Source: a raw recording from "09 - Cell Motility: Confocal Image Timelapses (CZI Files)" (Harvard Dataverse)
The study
Live cells with a constitutive red reporter were imaged hourly in hydrogels (3D culture inferred) under three conditions: Control, Stiff and CondMed (inferred: untreated, gel stiffening, conditioned medium). Each has three gels and three fields per gel, filmed in four sessions. Species, cell type and gel composition are not stated.

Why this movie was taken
It is one recording of many, made to track cell motility, and was not chosen for what it shows. This is Stiff, gel 1, field 2: 11 frames, 1 h apart, labelled hours 2-12; what hour 0 marks, and treatment timing and dose, are unknown. Both panels show one 639 µm field (10x confocal). Left (grey): red reporter, maximum projection of 27 planes (nominal step 5.67 µm), so depth is lost. Right: the same signal in red over middle-plane brightfield, used to track gel drift. Contrast is fixed within the movie; the brightest parts saturate. Drift in xy and focus is uncorrected: shared motion is gel or stage drift, and cells can brighten or fade by entering or leaving the imaged depth. Lack of red does not mean lack of reporter. Large round brightfield outlines are unidentified.

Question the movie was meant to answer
Do individual cells move or change shape over these hours, beyond any motion shared by the whole field?

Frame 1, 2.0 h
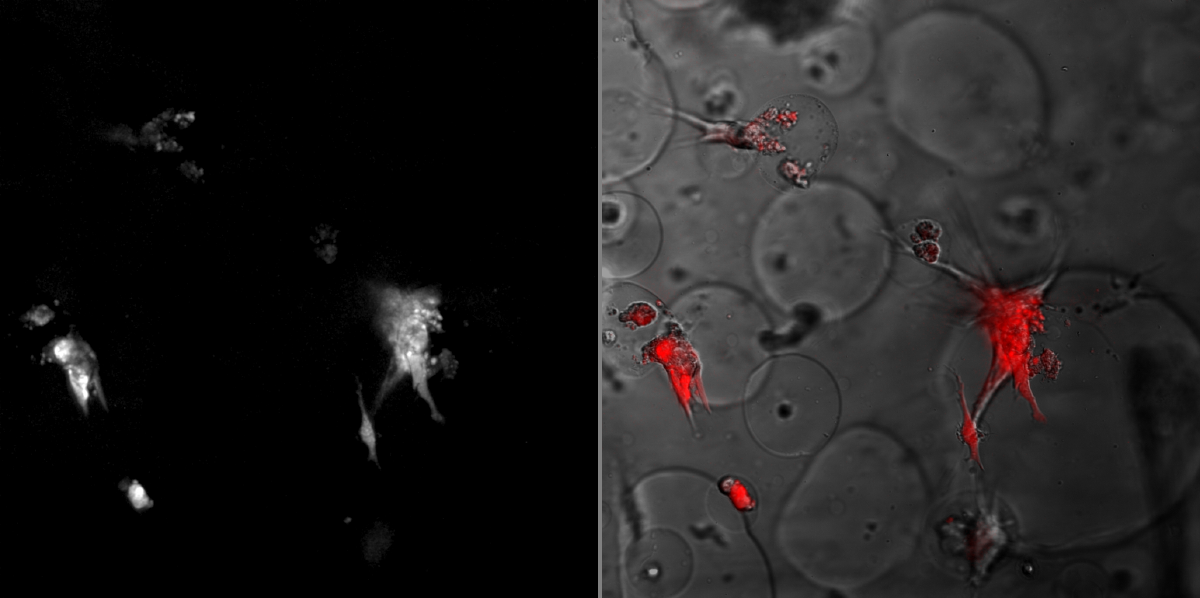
Cells carrying a constitutive red reporter sit in what is probably a 3D hydrogel under the Stiff condition. The reporter probably fills the cytoplasm, so it traces the shape of whatever lies in the imaged depth but does not report stiffness sensing. In other 3D gels, invading cells extend actin-based protrusions stabilized by microtubules, grip the matrix through integrins and pull with myosin (PMC10605924). To advance they must degrade, remodel or squeeze through the network, so a stiffer gel can give more traction yet also confine them. The movie asks whether individual cells move or reshape within this balance, beyond any motion of the gel itself.

At 2 h some cells have already spread. The largest labelled body, about 150 µm long and probably several cells, sends out tapered processes, with further brightfield extensions radiating beyond the reporter signal. A small spindle-shaped cell lies at its lower end, apparently against one of those processes, though the projection cannot prove contact. Just over 100 µm beyond it, a separate lower cell is visible mainly in brightfield and carries little reporter. At the left, a bright cell or pair also tapers to points, so these cells look polarized and anchored.

Others are compact, and several granular, lumpy bodies lie beside the spread cells. These could be blebbing or dying cells, debris, or rounded cells. One frame shows shape, not movement, so whether the processes are extending, retracting or static is still open.

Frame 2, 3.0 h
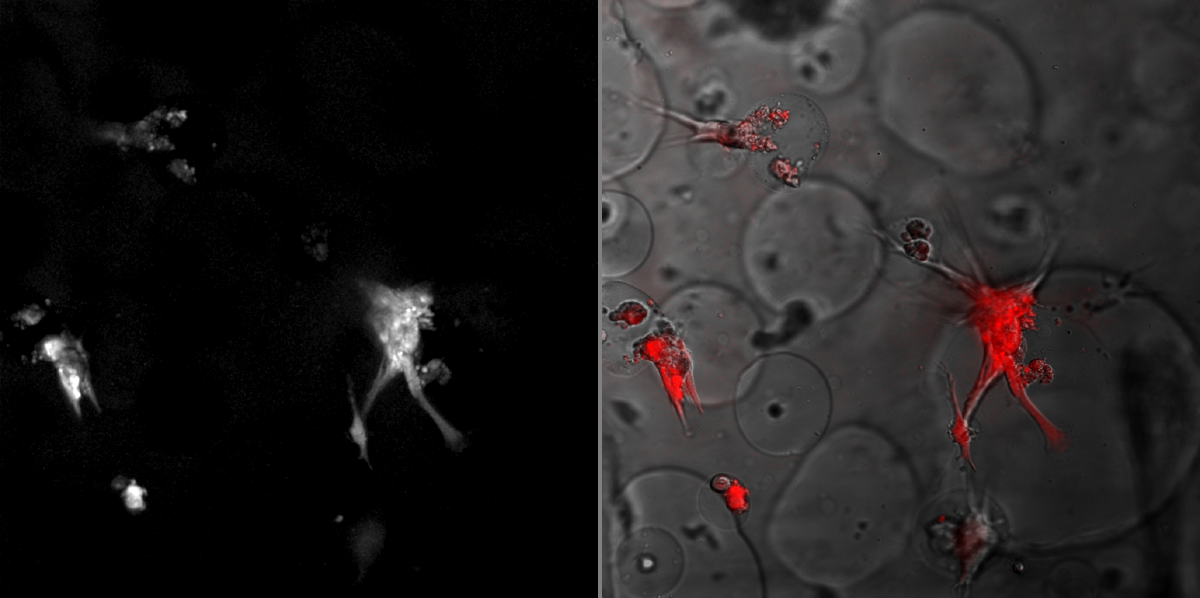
Over this hour the large spread body, or one cell within it, drives its lower-right process into the gel. After allowing for the field's shared drift of about 10 µm, the tip advances roughly 40 µm, while the neighbouring spindle cell moves only with the gel. This is therefore real reshaping, and it settles for this process the question left open at 2 h.

The process also thins near its base and ends in a broadened tip. That fits a leading protrusion, probably with actin polymerizing at the front, adhesions gripping the gel and cytoplasm flowing outward. The junction with the main body stays put relative to the gel, so this is extension rather than whole-body migration, though an elongated cell sliding out of a cluster could look similar. The granular body beside it shifts about 10 µm the same way, perhaps dragged along.

The process toward the spindle cell is brighter, but that could reflect a change in depth. The other labelled cells mostly follow the gel.

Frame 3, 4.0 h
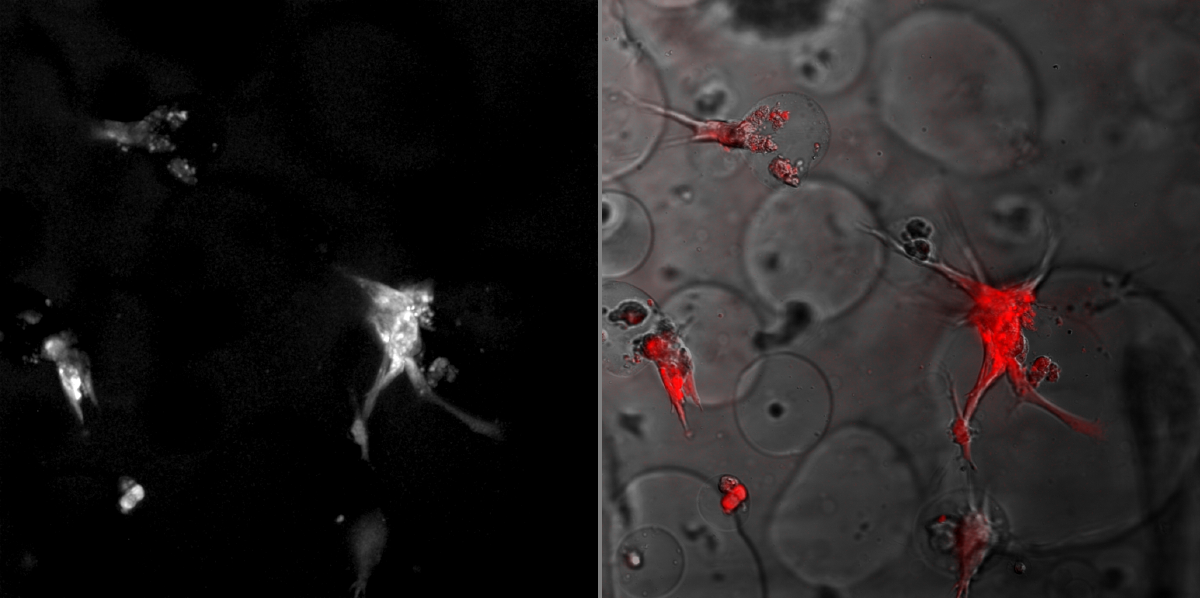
The lower-right process keeps reshaping, but it now changes direction as well as length. The round outlines barely drift, yet its tip lies about 45 µm away, mostly sideways. The proximal stem holds its place while the distal part swings outward by a little over 20° at a bend beside the granular body, and it becomes roughly 20 µm longer and fainter, with a slightly thinner shaft. Its tip is still about twice as broad as the shaft, so it still looks like an exploring front rather than a collapsing one.

A process gripped along its length should not sweep through intact gel. This one projects within a very large round outline beside the body, and if that is a fluid space or an interface, sweeping would meet little resistance. Alternatively the tip released and re-extended along an easier path, or a new branch replaced the old one: a short blurred fork now points down from the bend. Hourly frames cannot separate these, and a change of depth could contribute. The granular body shifts about 7 µm in the same direction, again consistent with being pushed or pulled by the process.

Reporter now clearly marks the large body's upper-left process, but brightfield already showed an extension there, so filling or a focus shift is as likely as growth. The compact lower-left pair rearranges its lobes in place, while an unlabelled round body nearby moves about 14 µm inside its outline. The spindle cell and main body stay put, so this remains protrusion without clear migration.

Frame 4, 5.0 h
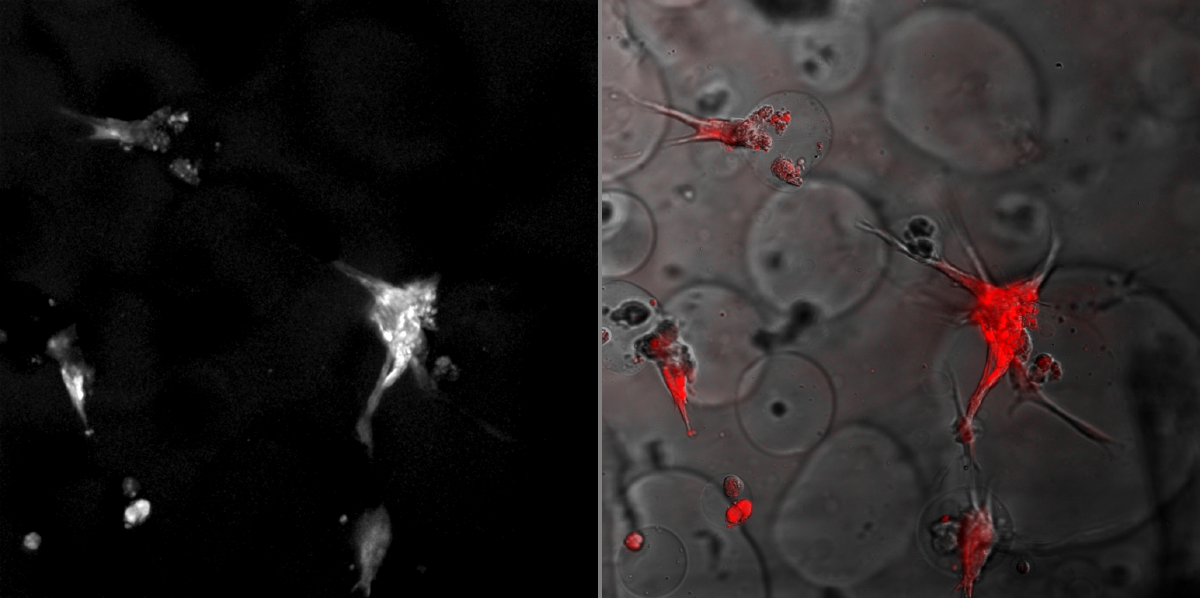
The lower-right process has stopped sweeping: brightfield shows it as a sharp, thin strand on nearly the same heading, its tip roughly 15 µm further out and frayed. The short fork at its base is also clearer and points downward, so the process is branched. The strand's distal half has nearly lost reporter, however. Cytoplasm may have drained back toward the body, leaving a slender, still-anchored process. Because the strand lies in the middle brightfield plane, it has probably not left the imaged depth, though the adjacent granular body also dims, so an optical contribution remains possible.

Reporter brightens in the main body and in the upper-left processes of this body and of the upper-left cell, along extensions that brightfield already showed, favouring filling or a focus change over new growth. The spindle cell holds its position but dims, while the lower cell brightens in place; opposite changes in two stationary neighbours also suggest a focus shift.

At lower left, the bright lobes separate from their dimmer neighbour, moving roughly 15 µm beyond the small shared drift, while a nearby round body moves about 18 µm the opposite way along the wall of its outline and becomes visible in reporter as it comes into focus. These compact bodies are therefore mobile, by crawling or by passive displacement in loose space. The spread cells remain anchored.

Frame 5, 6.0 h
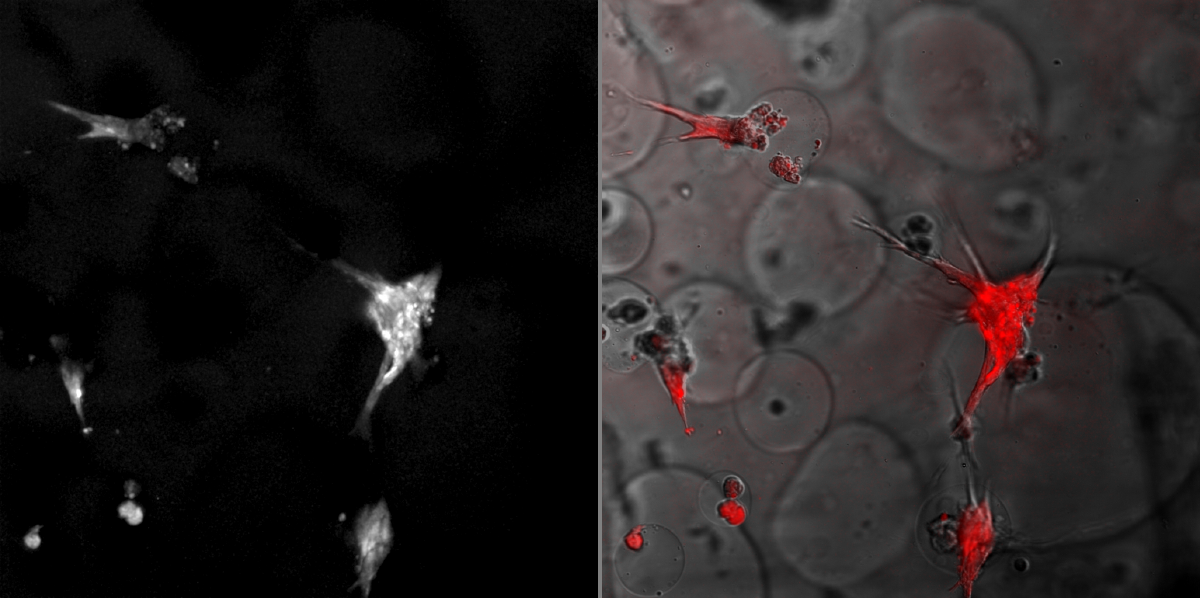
The large spread body has probably withdrawn the long branch of its lower-right process. The sharp brightfield strand, more than 100 µm long at 5 h, is gone, while the short downward branch from the same base remains as a faint, blurred stub about 45 µm long. The granular body beside the base has moved about 20 µm back toward the main body, far more than the nearly stationary round outlines. This supports a mechanical link: probably the tip adhesions let go and myosin tension, perhaps with elastic recoil, pulled both inward. A severed strand remains possible. Focus has begun to shift here, but a strand that long should still leave a blur, as the stub does. Reporter loss at 5 h now looks like a prelude to withdrawal, so "still-anchored" described a passing state. Growth, sweep and withdrawal within four hours suggest exploration without lasting grip. Long invasive protrusions elsewhere also extend and retract at about 25 µm per hour (PMC10605924).

The main body, spindle cell and lower cell hold their places. Reporter strengthens in the main body's upper-right process, the upper-left cell's process and the lower cell, but brightfield already showed all three, while the spindle cell and several granular bodies dim, so depth probably contributes. At lower left, the bright lobes shift back about 7 µm beneath their neighbour, arguing against sustained directional migration.

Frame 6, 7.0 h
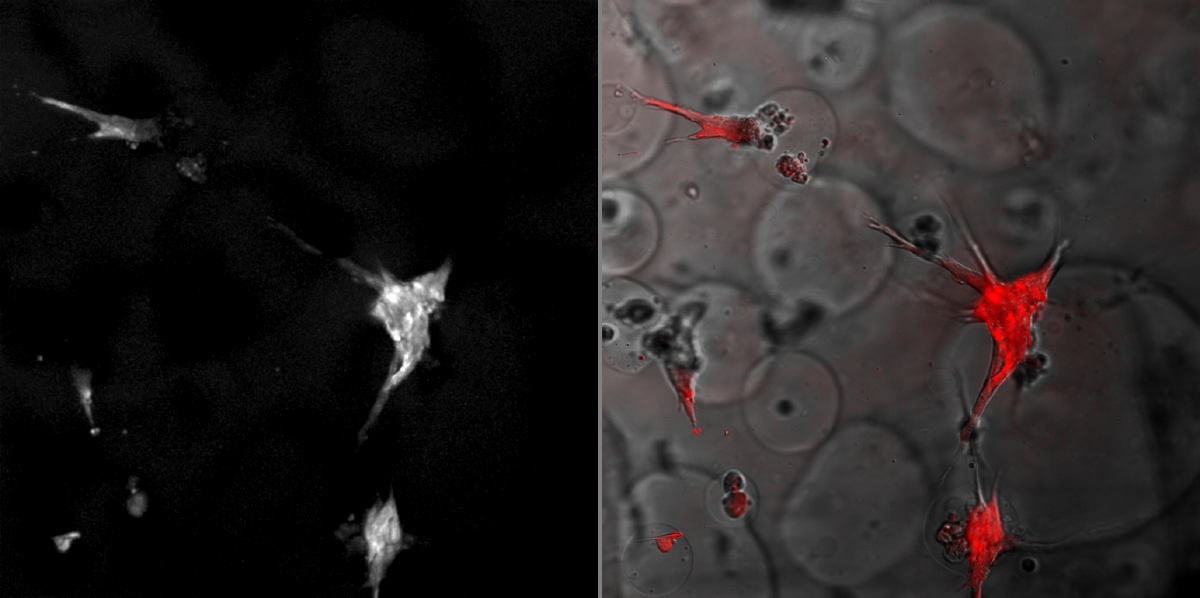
A compact cell at lower left makes the clearest move of any cell body so far. After allowing for about 8 µm of shared drift, it shifts roughly 27 µm across its round outline and changes from rounded to wedge-shaped, with a point facing its direction of travel. At 6 h it already had a small projection on that side, and a fine brightfield thread now trails behind it toward the wall it left. It therefore probably protruded, gripped and pulled itself along, and a trailing tether makes rolling less likely. It had crept along the wall from 2 to 5 h and now turns across the outline, so this is movement without a settled direction.

The large spread body stays anchored and has not regrown the long lower-right strand; only the short blurred stub remains. Its upper-right process keeps its length to within about 5 µm: the sharp part now ends in an outward bend, but a blurred strand continues along the old line, so it has not clearly retracted. Reporter reaches further into its base. The lower cell stays in place as its reporter strengthens and reaches the start of a side extension that brightfield already showed.

Several granular bodies and the base of the left tapered cell dim and blur together in brightfield, while the granular body beside the lower cell sharpens and brightens. That pairing points to a shift in focus, and dimming alone does not show death.

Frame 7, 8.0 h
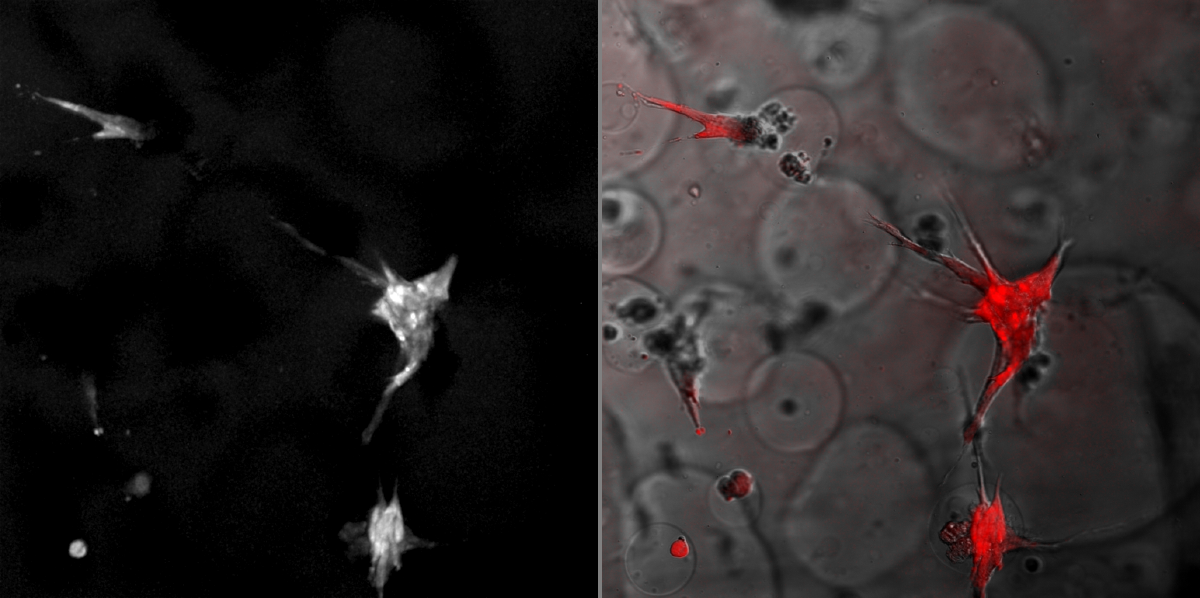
The compact cell at lower left lets go of its polarized shape: the wedge, its point and the trailing thread are gone, and it is now a nearly smooth sphere about 20 µm across with only a small knob. It has also shifted roughly 13 µm beyond the few micrometres of shared drift, partly continuing its 7 h course. Loss of adhesion would let cortical myosin tension round the cell, so the point seen at 7 h was probably a short-lived protrusion. Rounding before division or early death could look the same, and a rolling cell remains possible. In the nearby pair, the labelled member swings about 20 µm from beneath its partner to beside it, within their own small outline, which looks like the pair turning as a unit.

The lower cell keeps its place while reporter strengthens in its side extension and the paired spikes facing the large body. Brightfield already showed the side extension, so cytoplasmic filling or a depth change is likelier than wholly new growth. The large body stays anchored, with no regrown long lower-right strand.

The left tapered cell and upper-left granular bodies lose much of their reporter while their brightfield forms persist but blur. The left cell goes dark from its base toward its tip, in the order in which it loses focus, so a shift in imaged depth is the likeliest cause and the dimming does not show death.

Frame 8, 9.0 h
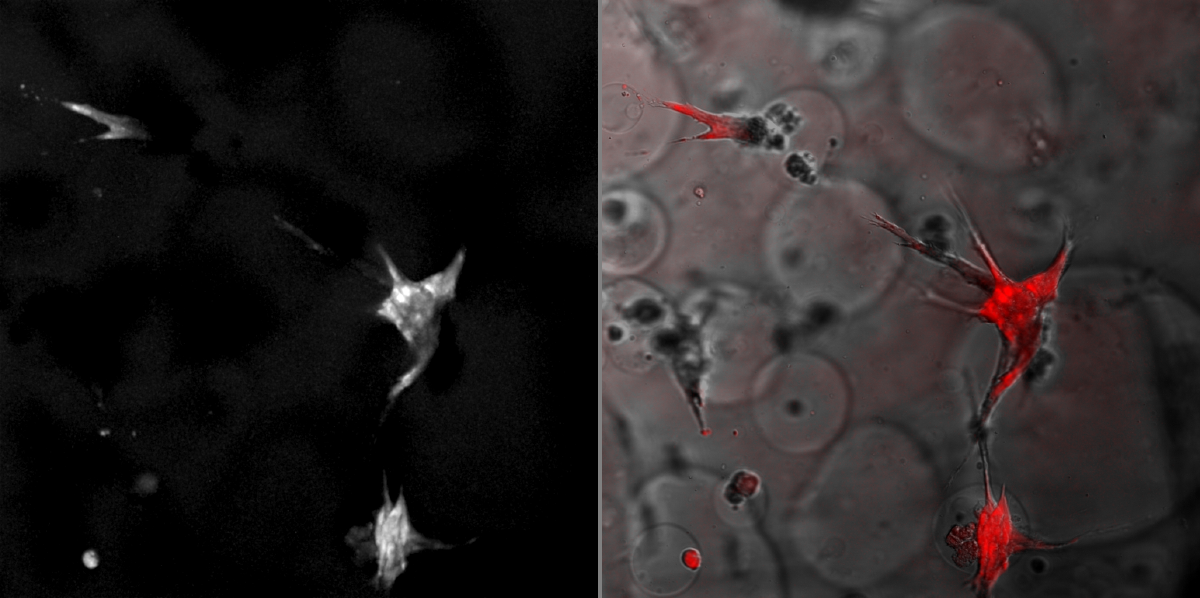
The spread cells show reporter in a changing set of processes they already have, while their bodies move only with the roughly 6 µm shared drift. The large body's process toward the spindle cell loses reporter over its distal 20-30 µm, yet brightfield structure still spans the gap. Meanwhile, reporter reaches about 25 µm further into a neighbouring upper process and 30-40 µm further, with a gap, along the lower cell's side extension, both already visible in brightfield. Cytoplasm could be draining and filling along anchored processes, but a continuing shift of focus through cells at different depths explains loss in some and gain in others more simply.

The upper-left cell's tapered end loses about 20 µm of reporter, leaving a thin, beaded thread in brightfield. This may be a thinned, still-attached end; the outermost specks were already there at 7 h, so they are not fresh retraction remnants. The left tapered cell is nearly dark apart from its tip, and its body has blurred with the loss. That favours departure from the imaged depth over leakage from a dying cell, which nothing here reports.

The rounded lower-left cell travels about 14 µm beyond drift, curving along the inside of its outline and growing no new point. It is therefore still moving, but without visible polarity, so rolling or sliding along a wall fits as well as crawling.

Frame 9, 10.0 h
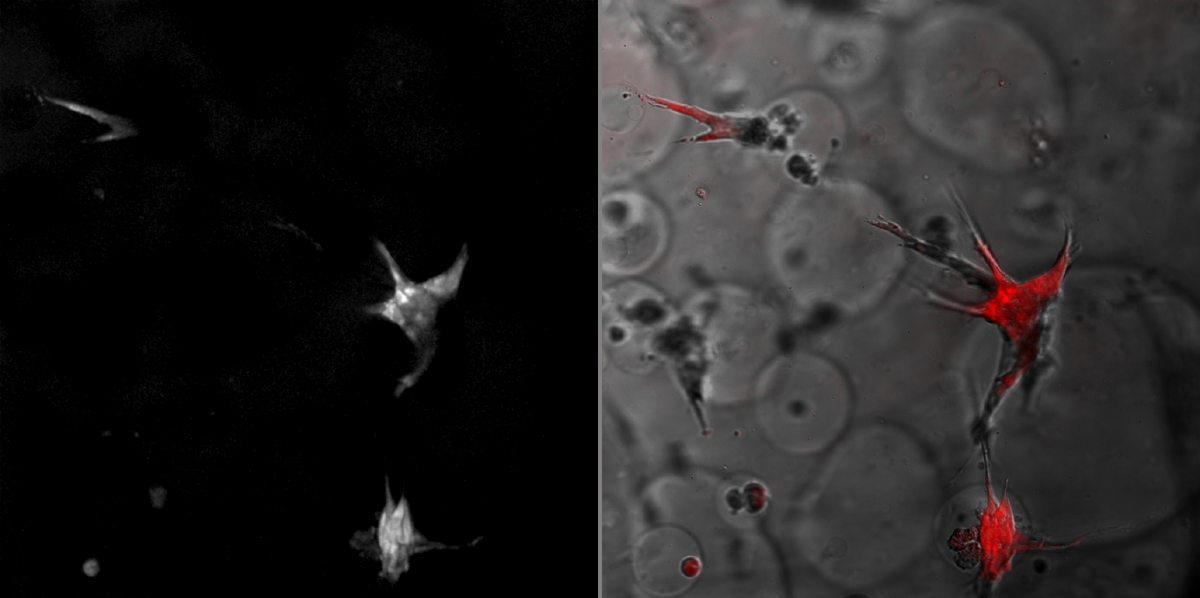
The spread cells hold their bodies in place while the visible reporter again shifts among existing processes and the round outlines barely drift. The upper-left cell changes most: its reporter reaches about 25 µm further outward as a thin taper through the gap left at 9 h. Brightfield had kept a beaded thread there, so the process probably persisted. Cytoplasm may have flowed back out, but regrowth or a change of depth would look the same.

The large body's process toward the spindle cell now ends bluntly, having lost about another 30 µm of reporter, though its blurred brightfield form still bridges the gap. Its left process gains about 15 µm along a known extension that is itself coming into focus. General dimming, including the background haze, makes faint tips unreliable and says nothing about cell health; other fields of the dataset dim in the same hour, control gels included.

At lower left, the round cell shifts about 8 µm inside its still outline without polarizing. The labelled member of a nearby pair swings about 15 µm around its partner, which looks more like rolling in loose space than crawling.

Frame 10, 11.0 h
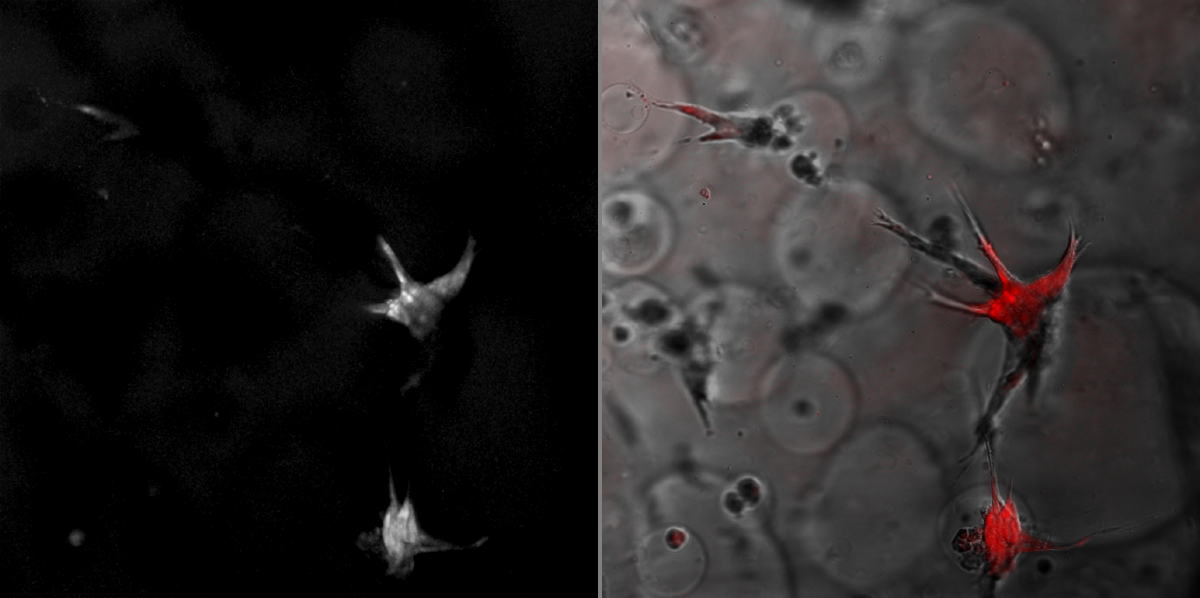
The large body's process toward the spindle cell loses nearly all its reporter, yet its brightfield form still bridges the gap, so the structure persists. Drainage toward the body now looks less likely: the near part also dims, a faint patch survives further out, and the remaining reporter stops abruptly at the body. The part that stays labelled is a three-armed shape whose arms are sharp in brightfield, whereas the part that has gone dark is blurred. This process therefore probably belongs to a separate cell at another depth, crossing above or below the three-armed one and leaving the imaged depth. A failing membrane that leaks reporter cannot be excluded, but it would not explain the blur. Background haze rises this hour, so general dimming is not the cause.

The upper-left taper, refilled at 10 h, fades again to a thin thread with specks; this reversal leaves flow and depth unresolved.

At lower left, the round cell travels about 35-40 µm across its outline against roughly 4 µm of shared drift, without elongating. Floating or rolling in a loose space, probably fluid, fits better than crawling. The nearby pair loses reporter. The spindle cell, lower cell and large body stay anchored.

